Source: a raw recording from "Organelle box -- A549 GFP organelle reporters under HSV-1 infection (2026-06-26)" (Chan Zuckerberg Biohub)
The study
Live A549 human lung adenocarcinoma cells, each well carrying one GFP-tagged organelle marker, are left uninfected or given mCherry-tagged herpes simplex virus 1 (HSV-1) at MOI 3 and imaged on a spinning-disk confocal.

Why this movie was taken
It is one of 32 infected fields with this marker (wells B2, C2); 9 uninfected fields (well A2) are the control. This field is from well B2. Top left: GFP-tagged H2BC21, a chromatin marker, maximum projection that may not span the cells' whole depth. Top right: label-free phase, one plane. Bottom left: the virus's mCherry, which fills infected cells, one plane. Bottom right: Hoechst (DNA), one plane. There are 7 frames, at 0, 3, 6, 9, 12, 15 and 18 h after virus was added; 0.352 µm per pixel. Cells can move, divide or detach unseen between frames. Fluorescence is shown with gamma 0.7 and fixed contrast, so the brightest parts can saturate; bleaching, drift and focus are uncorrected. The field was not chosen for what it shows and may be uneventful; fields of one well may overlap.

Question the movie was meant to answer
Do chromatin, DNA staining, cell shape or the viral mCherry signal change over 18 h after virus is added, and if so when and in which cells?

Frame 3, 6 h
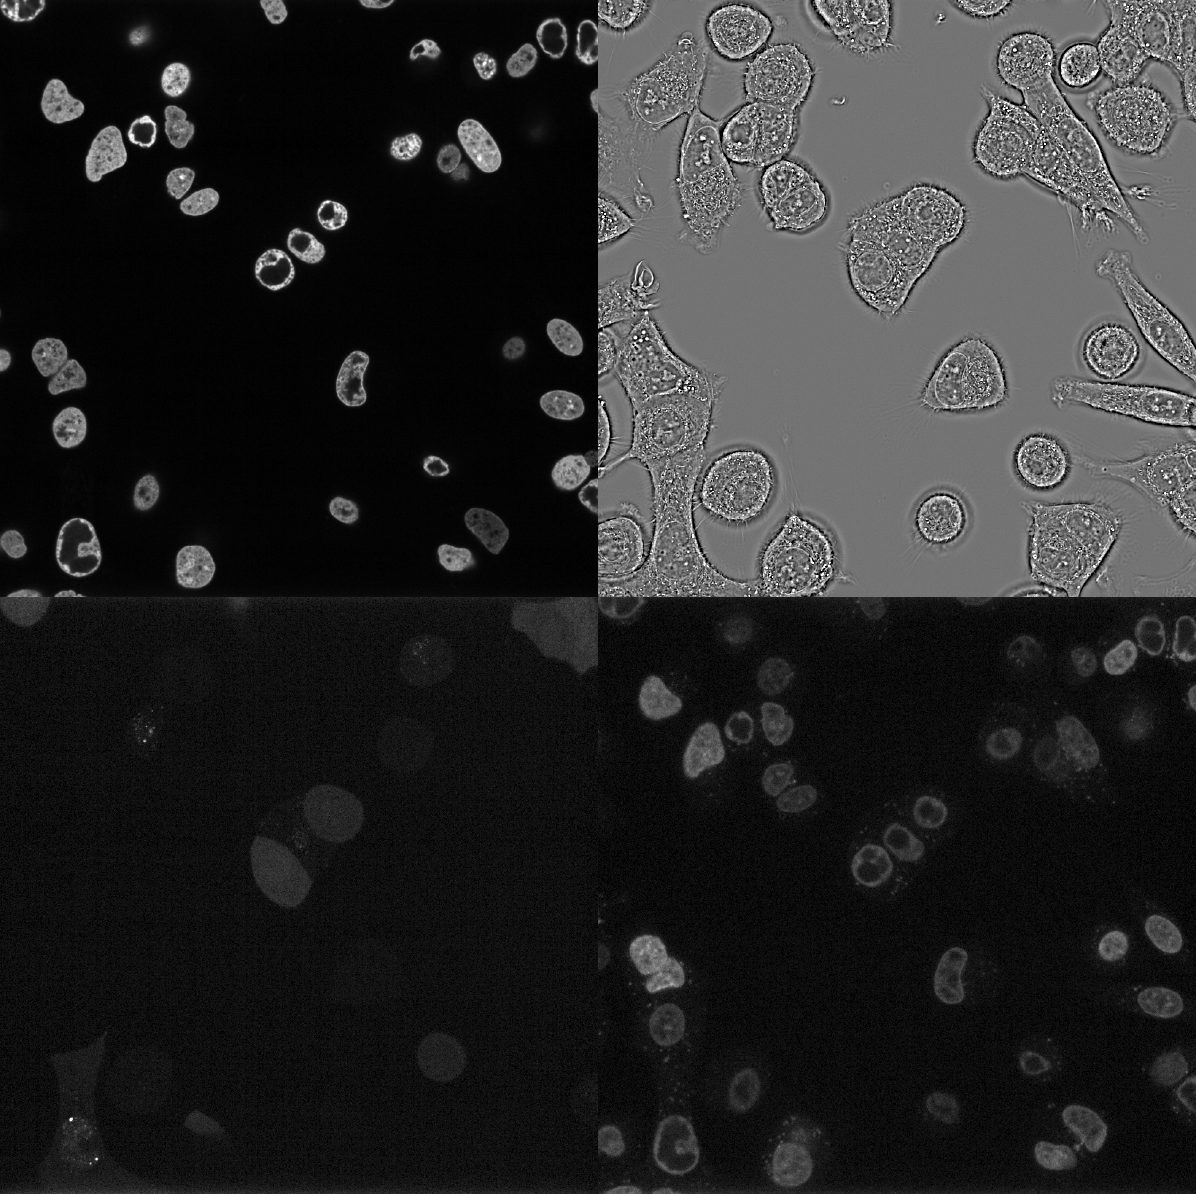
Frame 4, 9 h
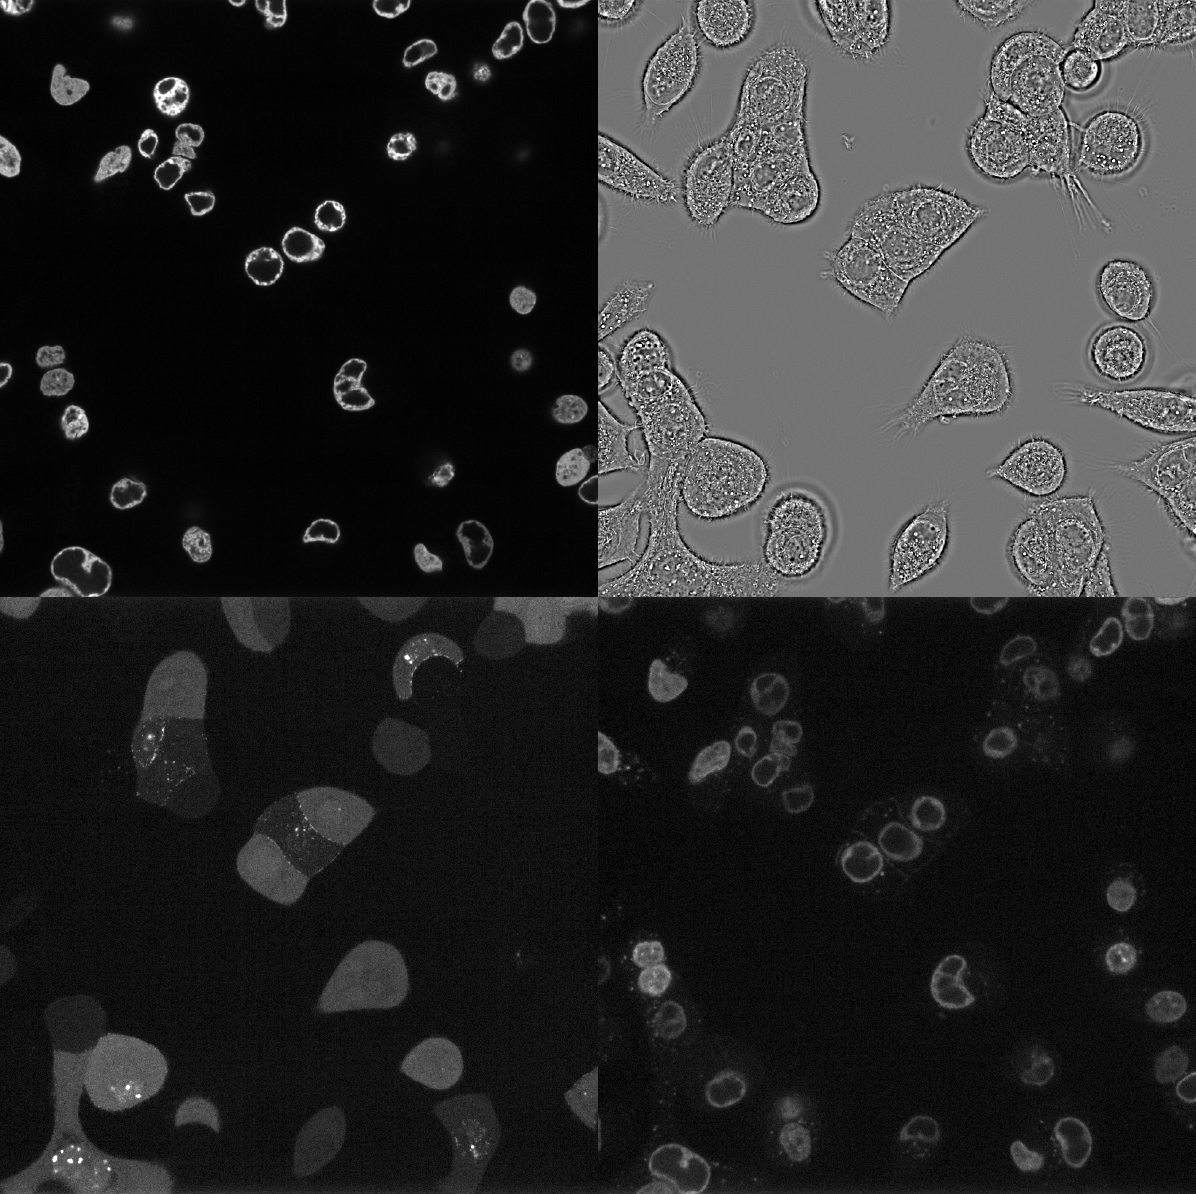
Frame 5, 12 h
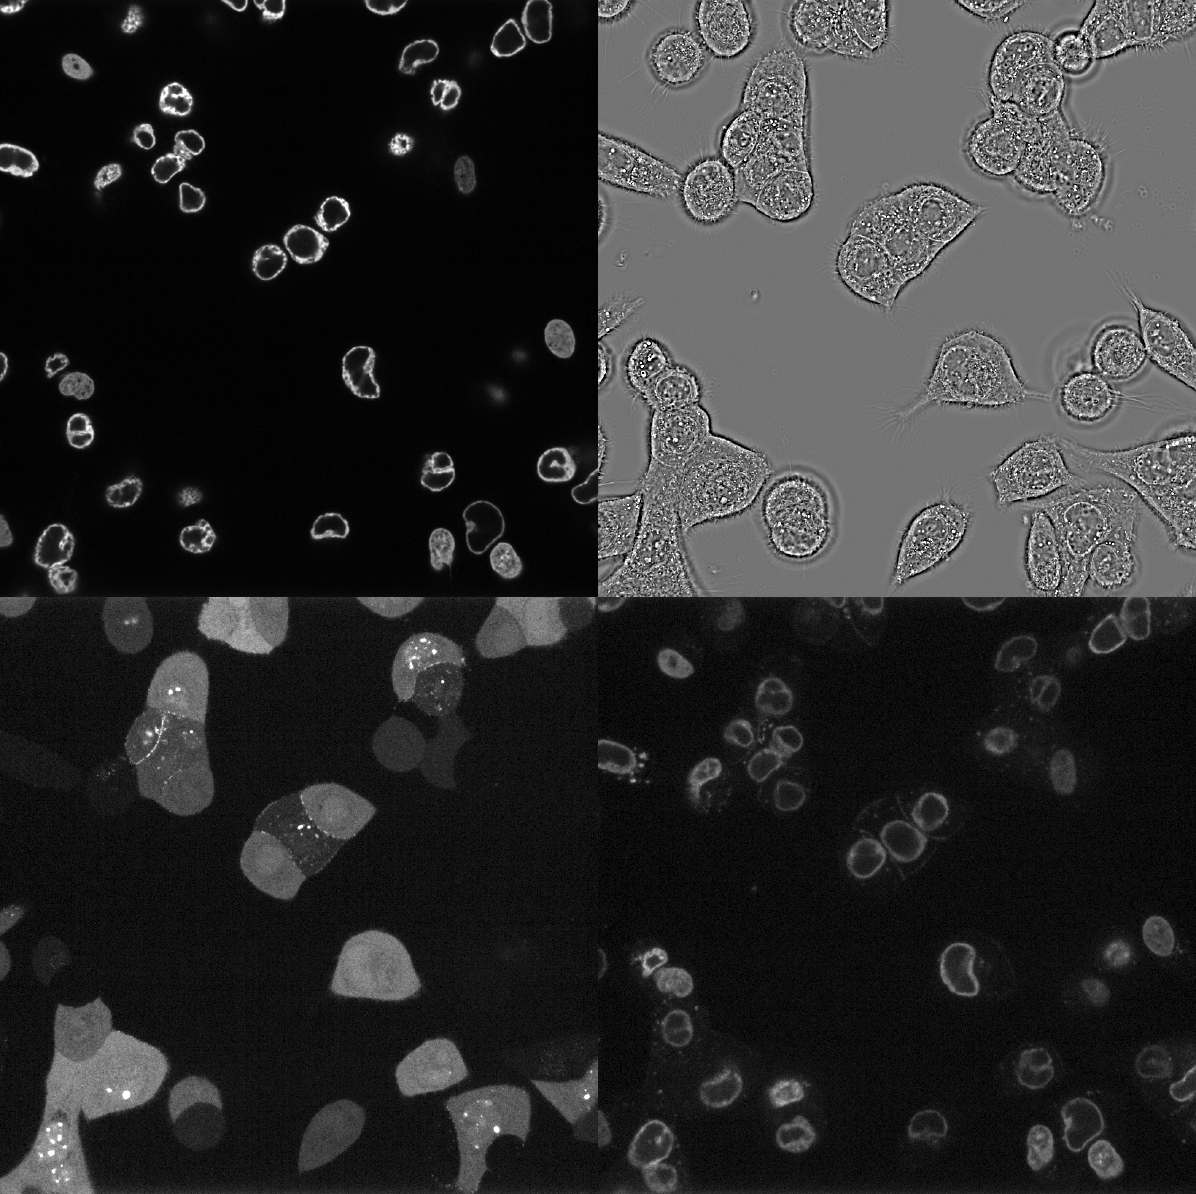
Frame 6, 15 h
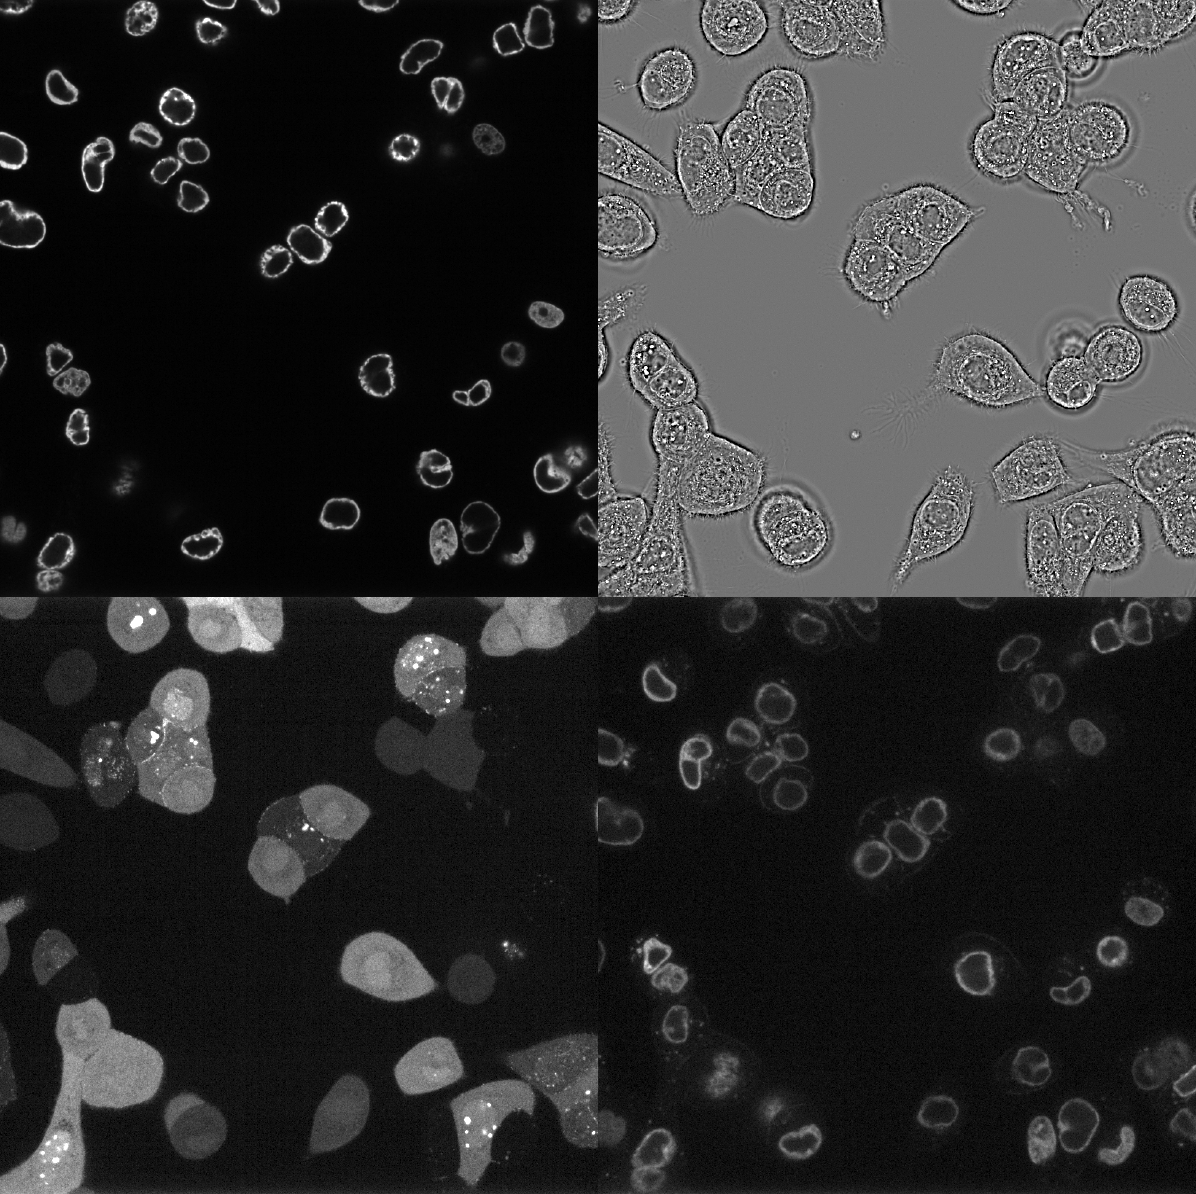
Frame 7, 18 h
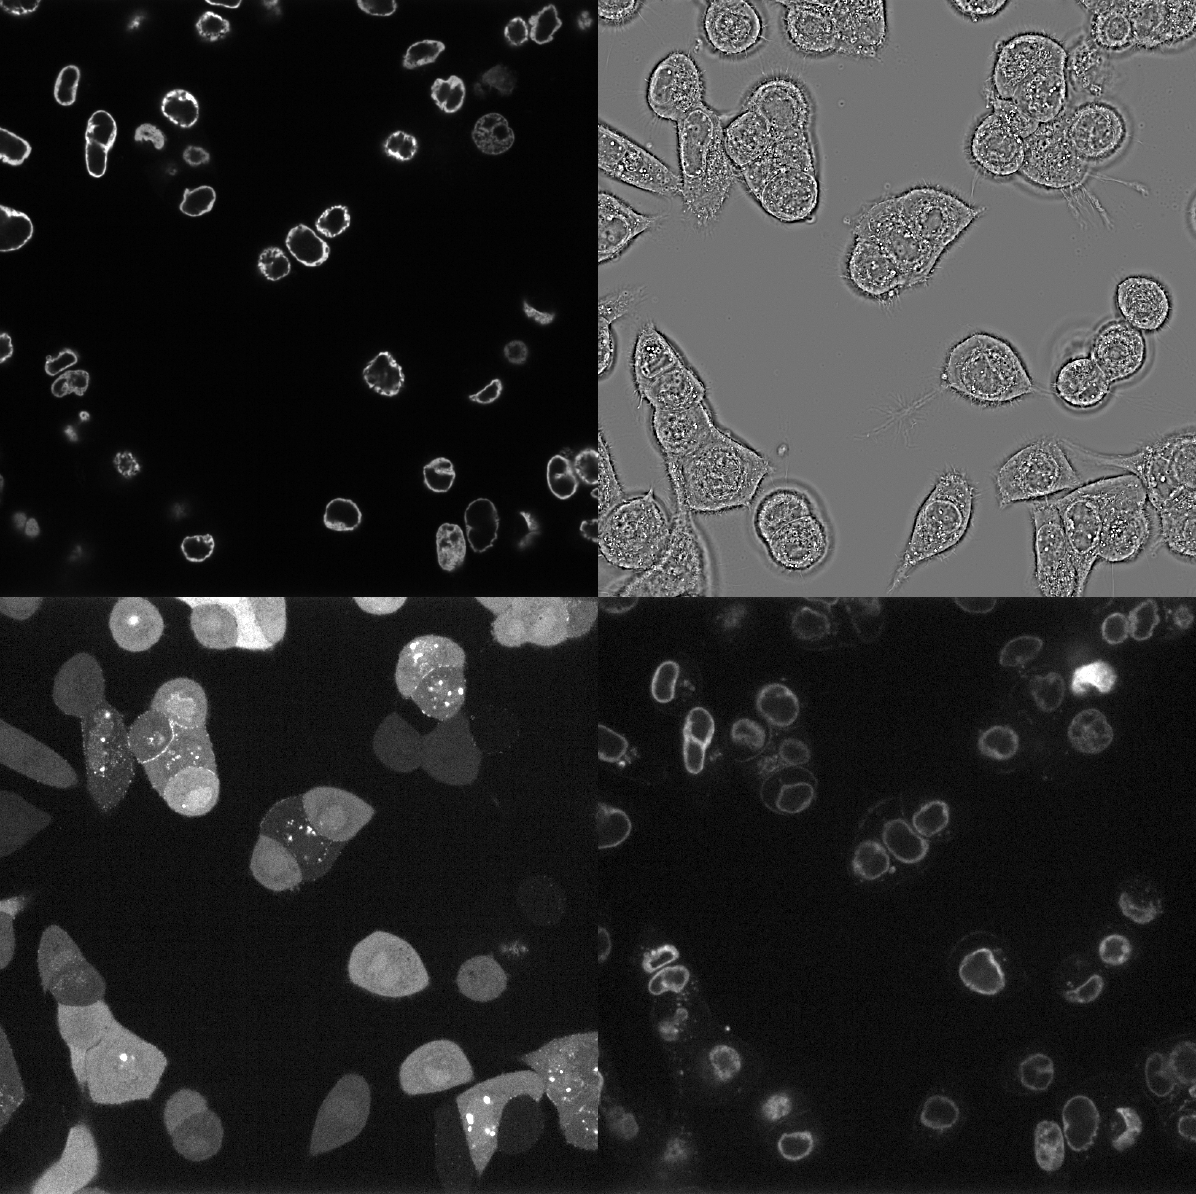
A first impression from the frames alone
A punctate, diffuse-poor reporter state seems set early and persists despite a full chromatin rim. Some cells hold mCherry mainly as puncta with little diffuse signal, while cells touching them fill evenly. In the upper-left and central clusters, puncta are visible in dim cells at 6-9 h, so they do not look like a late by-product of strong expression. The central middle cell keeps a complete H2BC21 rim and stays weak to 18 h. This may be a distinct cell state, with the reporter silenced, lost from the viral genome, degraded in lysosomes or taken up from neighbours, while replication-like nuclear remodelling continues (inference). It would mean the reporter under-counts advanced infections.

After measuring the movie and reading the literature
Early red dots rarely mean staying dim
Some herpes-infected cells show red dots while the rest of the cell is still faint, but 7 of 9 dotted cells that could be followed by eye were or became brightly red by 18 hours and one stayed faint, so the dots do not mark a lasting hidden-infection state.

Tests that would name the dots (capsid and lysosome stains, z-stacks, genotyping) cannot be run here, and the location test came out mixed. What the dots are is therefore untested.

Herpes-infected cells redden in different ways: some fill evenly, others first show dots. The first reader proposed that dotted, faint cells form a lasting state that hides advanced infection.

The central trio is as described. The middle cell has a complete chromatin rim from 9 h, carries dots, and levels at 60 units while both neighbours reach 234. It is low at four successive times, so one bad focal plane is unlikely. Dots are infection-specific: a strict detector finds 48 to 246 per time point in four infected fields and none in two uninfected ones.

The proposed state does not hold. Twelve tracks were scored as dotted at 9 h; by eye two are smooth cells and one track jumps. Of the nine left, seven are or become bright, one is intermediate and one, the central cell, stays low. Only four of the nine were faint at 9 h: two filled, one was intermediate, one stayed low. The right-hand cell, offered as a second example, rises from 18 to 361. In B_2_5 a faint, full-rim cell has no dots while its dotted neighbour turns bright. Diffuse level did not differ between dotted and smooth cells, though those classes contain border errors.

Location does not settle the cause. All spots together show no nuclear excess per cell (0.49 against 0.48 at 18 h), and small spots lie less over nuclei than expected. Bright spots away from edges are mostly over nuclei (92 of 113 at 18 h against 0.63 expected), but the edge filter was not applied to the expectation; with edge spots kept, the excess is weak (126 of 204 against 0.55). Border beads are visible. Nuclear bodies and border beads resemble tagged capsids, so I favour virion-protein assemblies at about 45%, with lysosomal mCherry at about 20%.

The imaging limits this. mCherry is one plane, so dots above or below a nucleus are not separated, and dots outside the plane are missed. Saturation and bright diffuse signal hide dots in bright cells. GFP is a projection, so I repeated the location test on single-plane Hoechst. Three-hour gaps hide transitions.

Variable late reporter level is known, and a tagged HSV-2 shows the same mixture of looks. One cell with weak red and a full rim warns against judging stage from brightness; it does not show a new state. Two viral forms in the stock remain possible at 7%.

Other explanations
1. Lysosomal or autophagic mCherry as the dots (about 20%). For: mCherry persists in lysosomes (abstract only); small spots are mostly outside nuclei. Against: border beads; large dots over nuclei. A mixture of dot types is quite possible.
2. Mixed viral genomes, one giving free and one giving assembled mCherry (about 8%). For: two looks side by side; only 4/28 smooth cells later scored punctate (not checked by eye). Against: many cells have both; ratio not two-grouped; bright diffuse signal and saturation hide dots, which lowers apparent conversion. Unexpected localisation after recombination is known.
3. Silenced or lost reporter in the central cell (about 5%). Against: mCherry is made and rises from 6 to 12 h.
4. Uptake from neighbours (about 5%). For: bright neighbours. Against: puncta near the nucleus at 6 h while neighbours are smooth.
5. Single focal plane: unlikely for the central cell (low at four times, sharp borders, nucleus sectioned in Hoechst), but can explain dots missing from other cells and dark crescents.
6. Autofluorescence or bleed-through: not the main cause, 0 strict spots in uninfected fields.

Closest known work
Nearest: PMC5977239 (opened in part): HSV-2 VP26-mNeonGreen shows cytoplasmic puncta, nuclear and membrane signal, and occasionally entire rounded cells without distinct pattern. Same mix of looks; different virus and tag, no tracking. What is left as new is only the tracked central trio and the count that 7 of 9 punctate cells are or become bright.
PMC3432071 (opened): tagged VP26, nuclear dots and aggregates increasing with time; Vero/HeLa, fixed, known tag.
PMC10883806 (opened in part): HSV-1 particles gather at periphery and cell contacts from 6-7 h; like the border beads, at higher resolution.
PMC12153267 (opened in part): late reporter varies strongly at MOI 5; 25% of cells express the immediate-early but not the late reporter. Covers the dim cells; no puncta.
PMC6570482 (opened in part): large single-cell variability in HSV-1 infection.
PMC4664988 (opened in part): fluorescent fusions and recombination giving unexpected localisation.
PMC12716837 (opened in part): cells progress through assembly at different rates.
PMC3931630 (abstract only): mCherry in lysosomes.

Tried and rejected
(a) My first claim that dots sit mostly in the nucleus: withdrawn as a general claim; no excess over all spots, and the excess in bright spots away from edges depends on a filter not applied to the null. The looser count of a check also showed no excess. (b) My first count of 10 of 12 punctate cells becoming bright: replaced by 7 of 9 after checking each track by eye. (c) A hollowness ratio from a check gave values above 1; not used. (d) Dots in chromatin-free space: not established. (e) Two-group tests: only log diffuse at 12-18 h prefers two components. (f) A check crashed midway; rerun in a check.

